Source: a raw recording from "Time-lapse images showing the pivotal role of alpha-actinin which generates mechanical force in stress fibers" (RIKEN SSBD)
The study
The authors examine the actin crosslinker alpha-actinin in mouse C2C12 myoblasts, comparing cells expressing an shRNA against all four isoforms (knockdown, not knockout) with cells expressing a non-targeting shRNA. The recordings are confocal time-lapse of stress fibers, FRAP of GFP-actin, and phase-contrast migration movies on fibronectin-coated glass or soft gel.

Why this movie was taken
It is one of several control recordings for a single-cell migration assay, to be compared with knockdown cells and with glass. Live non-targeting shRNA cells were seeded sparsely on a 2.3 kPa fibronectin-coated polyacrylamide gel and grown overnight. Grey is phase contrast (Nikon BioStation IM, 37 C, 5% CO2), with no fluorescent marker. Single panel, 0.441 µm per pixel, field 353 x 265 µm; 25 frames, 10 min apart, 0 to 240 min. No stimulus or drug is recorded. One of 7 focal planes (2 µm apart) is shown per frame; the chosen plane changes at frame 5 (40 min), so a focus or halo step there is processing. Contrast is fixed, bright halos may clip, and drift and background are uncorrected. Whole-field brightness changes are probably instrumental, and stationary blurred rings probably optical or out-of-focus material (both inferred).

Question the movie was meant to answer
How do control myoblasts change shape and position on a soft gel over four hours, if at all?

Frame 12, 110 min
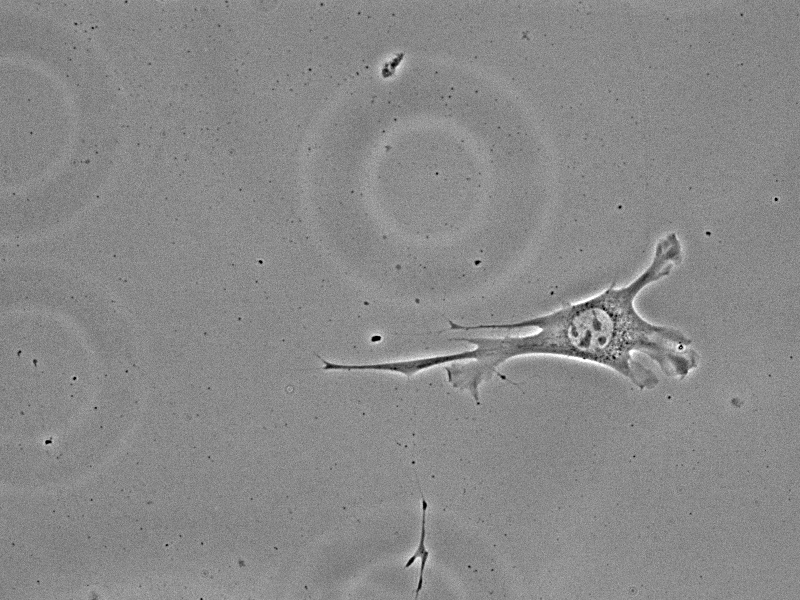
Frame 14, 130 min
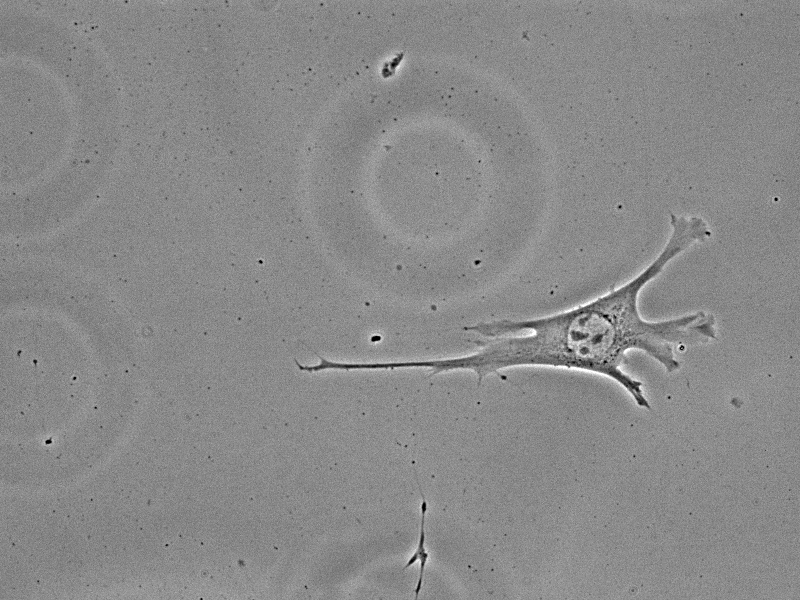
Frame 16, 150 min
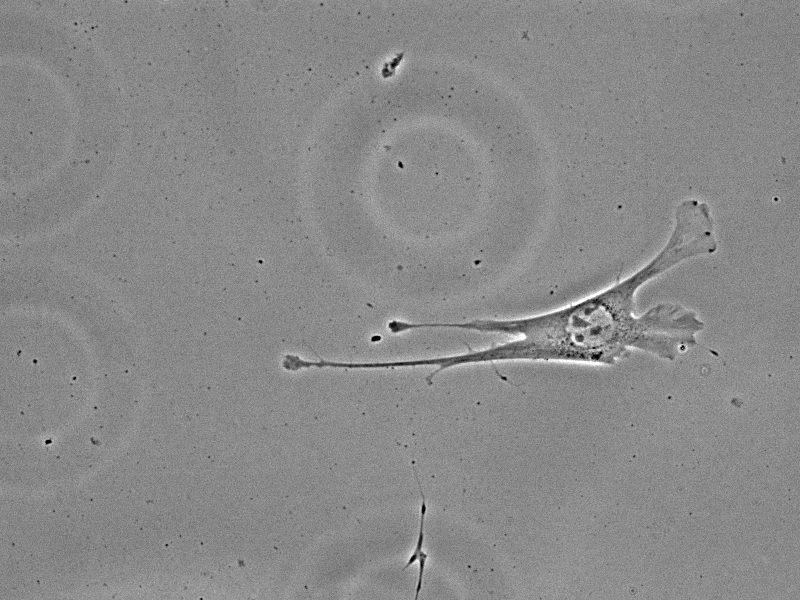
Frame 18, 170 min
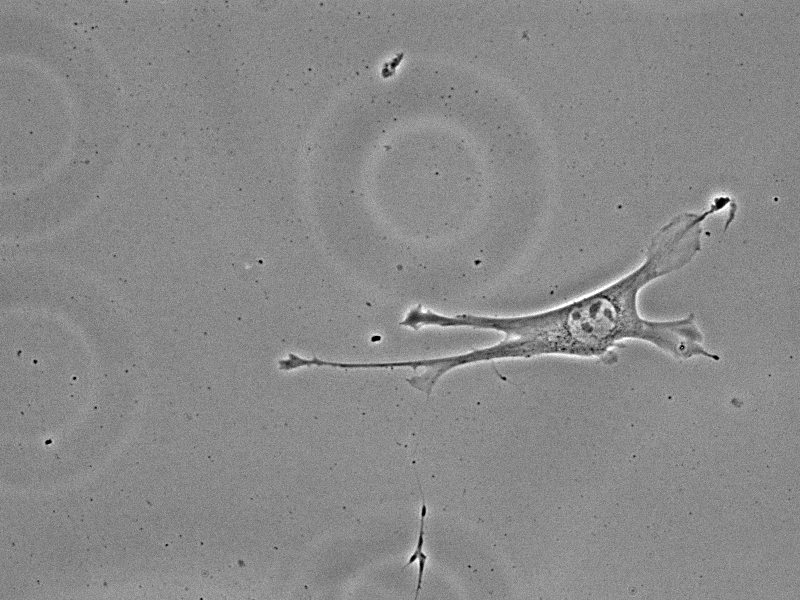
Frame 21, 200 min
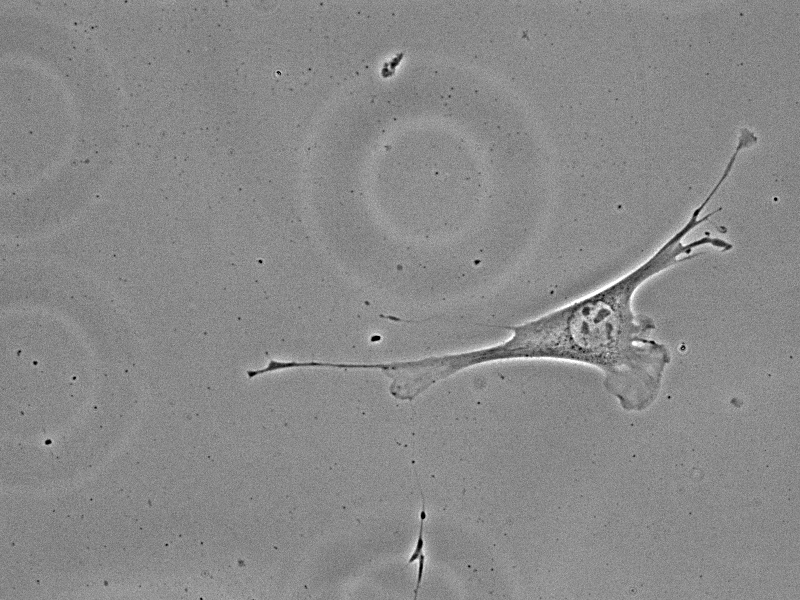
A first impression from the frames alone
Two neighbouring fronts spread in strict alternation, frame by frame, for 70 min. Seen in frames: the middle arm is a fan or thickened arm while the lower front is small or collapsed at 130, 150, 170 and 190 min. The middle arm is a strand or withdrawn while the lower front is a veil at 140, 160, 180 and 200 min. At 120 min both were spread, and at 210 min they merged into one perforated sheet, so the alternation has a clear beginning and end. The notes describe each front's spread-and-collapse cycle but not their opposite timing. Inference: the fronts may compete for a shared resource such as actin monomer, Rac activity or membrane, or inhibit each other through tension, and this would help explain why the cell stalls. The apparent 20 min period equals two sampling intervals, so the true cycle could be faster and aliased. The phase calls were made by eye on one cell.

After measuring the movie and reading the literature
Two neighbouring cell fronts take turns spreading
In one of six crawling muscle-precursor cells measured, two neighbouring front arms took turns spreading and shrinking for over an hour; the other five did not do this, pictures ten minutes apart cannot show whether the arms affect each other, and taking turns is already known in other crawling cells.

The cell is a control C2C12 myoblast on soft gel whose nucleus hardly moves from 110 to 220 min while arms work at its front. The first reader saw the middle arm and the lower front take turns. The frames agree: the middle arm is a fan or thick arm at 130, 150, 170 and 190 min and a strand or nearly gone at 140, 160, 180 and 200 min; the lower front does the reverse.

Divided at the visible notch, the middle area ran 319, 246, 296, 132, 277, 129, 251, 69 um2 and the lower 118, 138, 1, 162, 11, 149, 40, 324 um2. All seven steps were opposed. This survived fixed cuts from 20 to 36 degrees, reassignment of an ambiguous finger, and removal of any one frame; a cut through the lower front weakened it to 5-7 of 7. Drift, saturation and repeated frames do not explain it, nor does the single focal plane, which is constant in the window.

It is one pair of fronts in one of six cells measured. Five cells in three other movies, control and knockdown, had strict runs of only 4-5 intervals, and some of those cells also had sector pairs with strongly opposed changes.

What it means is open. The front is largely remade in each 10 min interval: footprints overlap by 4-19% one frame apart and 10-26% two frames apart, so cycles may pass unseen and the 20 min period is a sampling limit. If each front alternates on its own, opposite phase is close to a coin toss, and shifting one series in time gives correlations as strong as the real alignment. Shuffling this cell's frames gives as long a run in 6.3% of trials over all sector pairs. The test that would decide, imaging every 10-30 s, cannot be done with this file.

My best account (about 0.5, inferred) is that two fast neighbouring sites tend to be spread one at a time, with chance and coarse sampling making it look like a strict beat. The middle 'collapse' is often narrowing: its strand still reaches about 60 um from the nucleus. Rac, actin, membrane and tension were not imaged, and a link to the stalled cell body was not tested.

The behaviour is in print. The nearest paper opened, PMC5436877, has out-of-phase competing lamellipodia in melanoma cells; PMC7877599 has alternating front protrusions in four organisms, including mesenchymal stem cells. The probable source paper (PMC9958379, identified) was not opened. What remains is an unreplicated single-cell example of a known behaviour.

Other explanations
1. Two independent fast fronts, noticed after looking. For: independent random fronts give a strict 8-frame pattern in 0.24% of windows and 2.7% over 18 windows of one pair, before counting pairs and cells; shuffle P 0.063; circular shifts equal the real alignment. Against: frames 12-25 difference r about -0.86, P about 0.001, though the pair was chosen after viewing. About 0.3.

2. One wide front re-forming sideways across a boundary, so areas are opposed by geometry. For: fixed sectors cut single sheets (frames 21, 22); footprints mostly change; the knockdown cell without a long run (KD15_lower) also has a sector pair with difference r=-0.85 and control NT2_right one with -0.62, so strong opposition between sectors is not special. Against: notch-placed boundaries agree, and the middle strand reaches 59-61 um at frames 15, 17, 19 while a separate lower veil is spread at 17 and 19. About 0.12.

3. A true alternator with a period near 20 min. For: lag-2 autocorrelation in the window 0.60-0.70 (middle) and 0.29-0.34 (lower). Against: the period equals two sampling intervals; one cell. About 0.06.

4. Imaging or segmentation artefact: not supported by drift, repeat, saturation or boundary checks. The file shows a single focal plane, not a projection or average, and the plane does not change in the window, so plane choice could not make the alternation; a veil lifted out of that plane could be under-measured. The 10 min sampling could create the apparent period. About 0.02.

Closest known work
Nearest, PMC5436877 (passages opened): melanoma cells on fibronectin-coated post arrays with competing lamellipodia oscillating out of phase, modelled by shared Rac and Rho pools with matrix feedback. Same: one lamella expands as the other contracts. Differs: opposite cell ends, other cell type, patterned substrate, PI3K read-out.

PMC7877599 (passages opened): new pseudopods at the front alternate right and left through positional memory in Dictyostelium, neutrophils, mesenchymal stem cells and a chytrid. Same: two front sites take turns, including in a slow mammalian cell. Differs: the images it recorded itself were 1 frame per s, and each pseudopod was followed.

PMC7465517 (passages opened): an extending pseudopod lowers the chance of a second one 3.5-fold; front sites alternate. Essay, mainly Dictyostelium.

PMC7725310 and PMC3310873 (abstracts only): pseudopod start and stop statistics; an excitable-cortex model with global inhibition.

PMC11347286 (passages opened): source group's review; nothing on alternation in them.

Left as new: only that the pattern is seen between adjacent lamellar fronts of one C2C12 myoblast on a soft gel.

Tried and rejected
First segmentation missed dim veils; not used. Second picked up smooth bands outside the halo; it gave 6-7/7 opposed steps and was replaced. Steady combined area as proof of a shared resource: rejected, because it varies by 16-18% and geometry could give it. A general rule for neighbouring sectors: rejected; median difference correlation is 0.06 in the main cell and -0.20 to 0.25 in the five others. A stricter scan in a check found no strict 8-frame run in two other cells, though one (NT2_right) had 2-11 near-strict windows. A measured 20 min period: not supported. Blinded hand tracing was not done.

